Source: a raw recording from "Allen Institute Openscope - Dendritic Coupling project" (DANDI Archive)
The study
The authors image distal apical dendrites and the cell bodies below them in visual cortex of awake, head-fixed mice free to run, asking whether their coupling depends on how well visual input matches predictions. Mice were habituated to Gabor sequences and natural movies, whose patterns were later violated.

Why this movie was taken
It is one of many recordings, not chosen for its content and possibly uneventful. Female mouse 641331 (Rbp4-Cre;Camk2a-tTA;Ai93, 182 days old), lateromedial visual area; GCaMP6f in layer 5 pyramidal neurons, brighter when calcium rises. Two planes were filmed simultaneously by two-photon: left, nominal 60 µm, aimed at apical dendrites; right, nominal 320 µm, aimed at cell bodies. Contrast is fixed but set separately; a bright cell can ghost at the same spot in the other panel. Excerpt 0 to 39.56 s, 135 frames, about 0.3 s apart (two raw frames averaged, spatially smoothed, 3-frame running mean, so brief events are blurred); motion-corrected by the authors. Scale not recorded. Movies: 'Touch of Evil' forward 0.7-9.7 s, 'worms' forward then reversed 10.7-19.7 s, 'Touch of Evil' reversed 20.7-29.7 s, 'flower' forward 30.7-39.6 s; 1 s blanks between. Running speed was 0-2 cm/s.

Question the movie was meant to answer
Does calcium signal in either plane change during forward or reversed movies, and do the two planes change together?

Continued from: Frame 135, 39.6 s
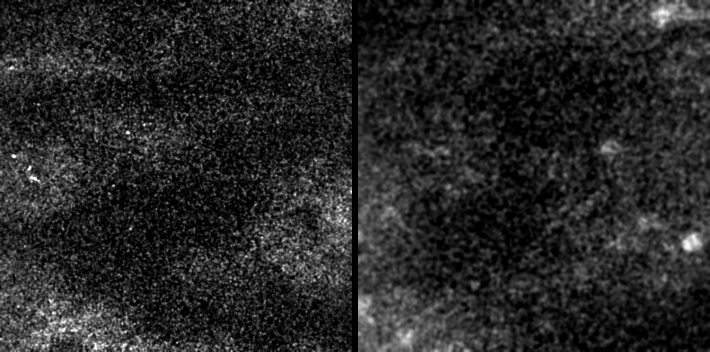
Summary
Layer 5 pyramidal neurons receive inputs at both a superficial tuft and a deep soma. Spikes or dendritic regenerative events admit calcium, which brightens GCaMP6f until it is cleared. Over these 40 s the population fired sparsely, with most isolated somatic flares lasting about a second. The upper-edge soma was bright at the start, dimmed by 1.5 s, and probably burst again around 2.4 to 3.0, 5.9 to 6.5, 8.0 to 8.9 and 34.0 to 34.8 s. Clusters of several sites appeared at 7.4 to 8.6 s and 11.2 to 11.8 s, with a weaker one at 29.2 to 29.8 s. The steady cell and a mid-field soma flared about 0.3 s apart, peaking at 38.1 and 38.4 s. In the dendritic plane a few puncta persisted, and thin processes brightened briefly at 2.7 to 3.2, 7.1 to 8.6, 10.9 to 11.5 and 21.8 to 22.7 s; another rose from 37.5 s and was still bright at the end. Side processes and dark gaps also wavered, probably partly from depth movement. A diffuse background rose and fell together in both planes by similar amounts over tissue and the dark areas between tissue patches, so it is probably stray light or scattered fluorescence rather than calcium in particular cells.

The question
The movie answers this only partly. Somatic-plane calcium changes during both forward and reversed clips: 3.0, 8.0 and 34.0 s fall in forward presentation, 25.4 and 29.5 s in reversed 'Touch of Evil'. However, sites also brightened in the blanks at 10.0 to 10.3 s and 20.1 s, and no shared cellular response followed every onset or reversal. The cluster that climbs by 11.2 s, half a second into 'worms', is the best candidate for an onset response; one of its sites brightened weakly again after 'flower' began but not after either 'Touch of Evil' onset. With one presentation of each sequence, stimulus locking cannot be tested. The planes did tend to be active together: dendritic-plane transients overlapped somatic ones more than when one record was shifted in time against the other, most clearly at 2.7 to 3.2, 8.0 to 8.6 and 11.2 s. This rests on few events, and shared depth movement could contribute. No branch can be assigned to a soma, so it shows co-activity rather than coupling within a cell. Somatic flares without a tuft event, as at 18.6 and 25.4 s, are also expected: in primary visual cortex almost all tuft events had a somatic partner, about 40% of somatic events faded before the tuft, and visual stimulation did not change coupling [PMC6974354]. Quiet spells do not prove silence, since population imaging often misses one or two spikes [PMC8060029].

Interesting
First, a thin branch in the upper corner of the dendritic plane lit up at 7.1 to 8.6 s, near the position of the upper-edge soma and overlapping its burst. When that soma flared more strongly at 34.0 to 34.8 s, the branch rose only faintly. The first event may be tuft calcium from that cell or another; I am fairly sure of the brightening and unsure of the owner. Tracing the dendrite through a z-stack, then comparing branch and soma over many bursts, would test it.

Second, the mid-field soma and the steady cell flared together at about 38 s, although the patches between them did not. They could share input or have coincided by chance. Repeating 'flower' many times and comparing pairwise correlations with shuffled trials would test it.

Third, the two brightest dendritic puncta varied by only about 10% throughout while soma signals fluctuated. They could be ascending dendrites with high resting fluorescence or autofluorescent granules, perhaps lipofuscin; I cannot tell which. A z-stack would show whether they continue as processes, and a second emission channel would expose autofluorescence.

